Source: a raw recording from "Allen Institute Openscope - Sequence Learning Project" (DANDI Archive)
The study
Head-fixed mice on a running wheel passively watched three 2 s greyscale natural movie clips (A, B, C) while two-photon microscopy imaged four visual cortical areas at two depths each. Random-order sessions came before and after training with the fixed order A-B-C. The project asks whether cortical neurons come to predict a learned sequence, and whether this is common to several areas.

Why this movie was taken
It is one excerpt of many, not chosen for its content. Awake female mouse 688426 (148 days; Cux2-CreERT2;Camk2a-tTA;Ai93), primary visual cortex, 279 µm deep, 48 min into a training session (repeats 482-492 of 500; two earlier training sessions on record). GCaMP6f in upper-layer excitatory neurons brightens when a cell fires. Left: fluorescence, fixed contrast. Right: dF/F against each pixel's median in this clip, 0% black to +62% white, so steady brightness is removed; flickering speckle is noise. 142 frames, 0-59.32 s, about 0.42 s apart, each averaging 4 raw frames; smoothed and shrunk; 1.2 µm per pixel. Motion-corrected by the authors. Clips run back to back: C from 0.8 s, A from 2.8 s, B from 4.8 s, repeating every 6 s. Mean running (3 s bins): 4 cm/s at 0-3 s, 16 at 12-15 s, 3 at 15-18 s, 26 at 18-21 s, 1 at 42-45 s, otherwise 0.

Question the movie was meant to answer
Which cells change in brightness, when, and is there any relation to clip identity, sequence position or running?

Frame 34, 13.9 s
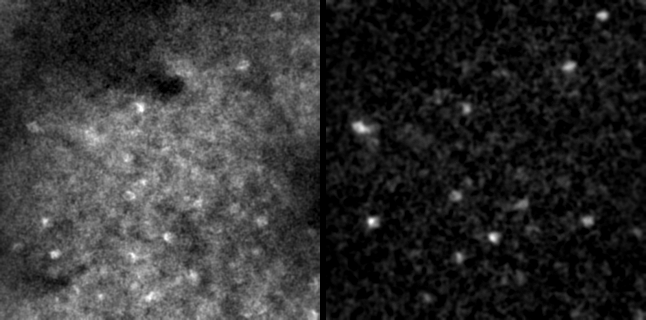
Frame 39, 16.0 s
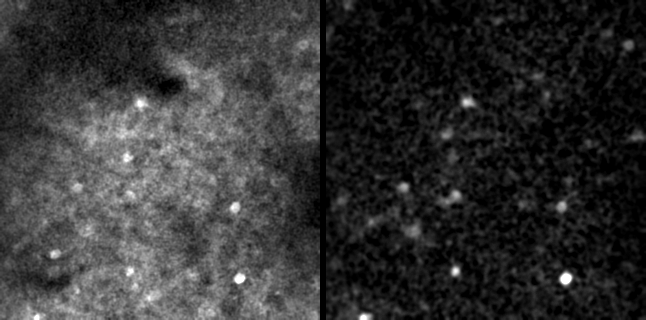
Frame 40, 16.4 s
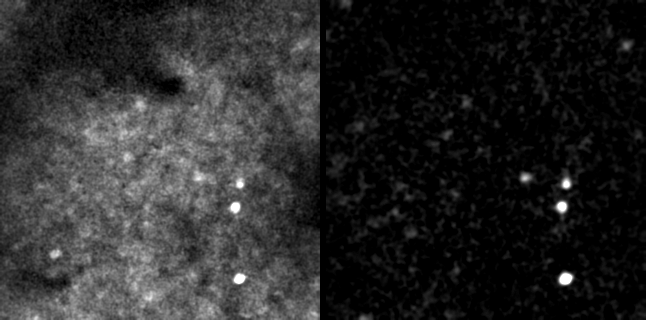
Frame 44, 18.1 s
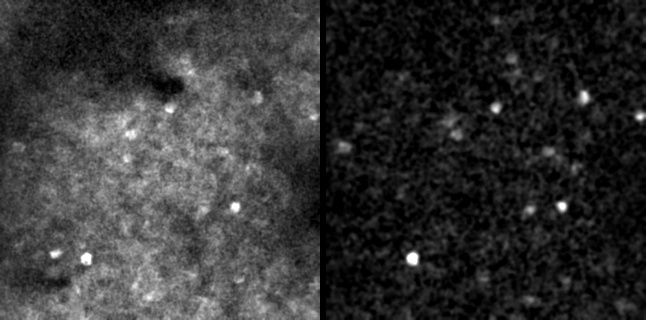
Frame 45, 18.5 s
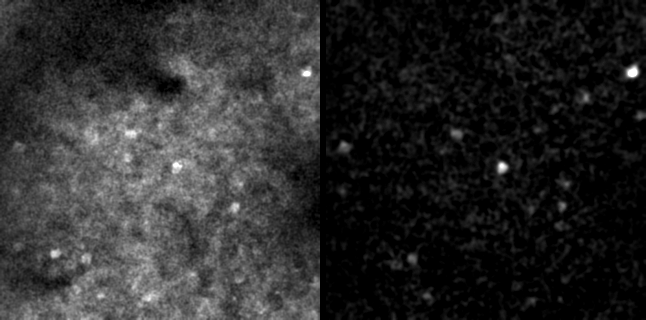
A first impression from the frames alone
The same small group of neurons co-fires at 13.5 s and 42.1 s, in different clips but both in bins with running. Seen: at least four of the roughly eight to eleven somata raised at 13.5 s lie at the same positions as somata raised at 42.1 s. These are the upper-left neuron (moderate at 13.5 s, saturated at 42.1 s), one upper-right soma and two below-centre somata. A faint third spot between the below-centre pair also recurs. The notes treated these as new cells at 42.1 s. The first event is 0.7 s into C and the second 1.3 s into B, so clip identity and sequence position do not explain the recurrence. Both fall in 3 s bins with some running (16 and 1 cm/s), and the group is not seen together in the other frames shown here. Inference: this could be a co-active ensemble linked to movement onset or arousal, or reactivated internally, overlaid on the clip response. It would mean running has an effect on specific cells that a population count misses. Main alternative: a shared axial shift during movement brings the same cells into focus. The upper-left cell's saturation for over a second and the cells' unequal decay argue against this but do not exclude it. I matched the positions by eye, after the fact.

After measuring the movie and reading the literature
Four neurons fire together twice, then separately
Four neurons in a mouse's visual cortex lit up together twice, 29 seconds apart and during different film clips, both times near the start of some running, but in one minute filmed two days earlier the same four never started together, so a lasting group is not shown.

What cannot be settled comes first. Whether movement, arousal or wiring brought these cells together needs pupil, face and full-rate running over the whole session, and a z-stack. None is available here.

What is seen is simple. Upper-layer visual neurons are mostly silent, and four of them, 46 to 198 µm apart, brighten together at 13.5 s and again at 42.1 s. Their positions agree to about a micron, so the first reader's match by eye is right. Eight of their ten onsets in the minute are in these two events. A fifth, faint spot does not hold up. The clips differ, and so does the time within them.

Is it more than chance? For onsets in the same frame, this is the most repeated group in the movie, with search-corrected p between 0.003 and 0.017, and it stays the best pair across six detection settings. Allowing one frame of slack weakens it to between 0.02 and 0.25. Averaging limits simultaneity to 0.4 s. I judge it probably real, on two events.

A focus shift is unlikely but tested along one depth direction only. Some background measures go slightly the other way.

The running link has evidence on both sides. Both events fall in the first 3 s bin of a run, 2 of 2 runs beginning in this clip, though one bin averages only 1 cm/s. Running also raises onsets in all the other cells (42% against 24% expected), so it is not special to this group. Nor is a general burst the whole answer: at the first event the other cells were quiet until the next frame.

In the same mouse two days earlier the field registers at 0.95 and all four cells are active. None of their eight onsets is shared, and none of three runs starting in that clip recruits all four. This speaks against a fixed running unit. It does not exclude a rare one: at two joint events per minute, an empty minute has a 13.5% chance, and day and stimulus order differed.

My reading is therefore a real but loose or session-specific co-activation, perhaps aided by a change of state (55%, cause inferred). The nearest paper that I opened, PMC8376248, already describes recurring coactive groups in awake mouse visual cortex, some lasting weeks and others only one session, and compares them with locomotion. PMC5030095 shows running effects cell by cell. The dataset record reports nothing on this, and no source paper was found. What is left as new is one instance, so I score it low.

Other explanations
1. Chance coincidence of sparse cells, about 20%. For: tolerant tests up to p = 0.25, finding picked post hoc. Against: same-frame p 0.003-0.017 and stable over ROI settings.
2. Fixed group driven by run onset, about 12%. For: 2 of 2 in-clip run starts recruit 4 of 4 cells; 9 of 10 onsets in running bins, null 22%. Against: in rec_16015396 0 of 3 runs starting in the clip (0 of 4 counting one already under way) recruit all four jointly; cells active within those runs were 3, 2 and 0, at different times. The 26 cm/s bin here adds none. Running raises other cells' onsets too: 42% in running bins vs 24% null here, 68% vs 59% there, with the four excluded (3 s bins, few runs, so p is only nominal). In rec_16015396 the four: 75% vs 58%, p = 0.14.
3. Internal reactivation or a stable ensemble that fires rarely, about 10%. Not excluded by one-minute samples; no direct evidence.
4. Axial or lateral shift, about 2%. Against: lateral shift at most 0.22 px; projection on the difference to the rec_16015380 plane z = -0.2 and 1.0, where 5% mixing would give 3.1. For: frame 101 has low similarity to the reference (6th and 12th lowest of 142, also expected from many active cells), residual background similarity of 33/101 is at the 95th-96th percentile though small (r 0.03-0.07), frame 104 scores z = 3.1, and BC2 would brighten toward that plane. One axial direction only.
5. Interictal events (PMC5604087), about 1%: few cells, 2 per minute, below the reported >0.1 Hz.

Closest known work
Nearest opened: PMC8376248 (passages). Same: awake mouse visual cortex layer 2/3, two-photon; recurring coactive groups above shuffles, some stable for weeks, some in a single session; ensemble and single-cell correlation with locomotion plotted in supplements. Differs: formal detection, longer sessions, no natural-movie sequence training. What is left as new here is only the instance: one four-cell group, twice, across clips.
PMC5030095 (opened): 47% of layer 2/3 excitatory cells locomotion-responsive during visual stimulation; cell by cell, not groups.
PMC8397750 (opened): sparse, variable episodes during repeated natural movies in V1; clip-locked, ours is not.
PMC5604087 (abstract only): interictal-like events in GCaMP6 lines. PMC7318612 (abstract only): z-motion artefacts.

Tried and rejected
An earlier reading, that both events ride on population bursts, was narrowed: with the four excluded, frame 33 is not a burst. Automatic matching first gave three cells because z-scoring misplaced saturated UL; centroids fixed it. Fifth cell dropped. Other movies: no same-frame group above chance in 5 of 5 (lowest p 0.32), but tolerant tests did give 4 shared cells in rec_16015396 (frames 7/78, p = 0.01) and 6 in rec_16015244 (25/53, p < 1/300, about two clip cycles apart), at the lowest threshold only. So such repeats are not unique to this movie, and the measure can find them. Registration to rec_16015380 too poor to call cells silent.
Could processing produce it? There is no depth projection. Averaging 4 raw frames limits 'together' to about 0.42 s (two cells were already rising at frame 32) and could make staggered onsets look simultaneous, but cannot place light in the same four cells twice. Median subtraction cannot either: the cells show in the raw panel. Excerpting leaves 59 s of about 70 min, so recurrence rate is unknown.

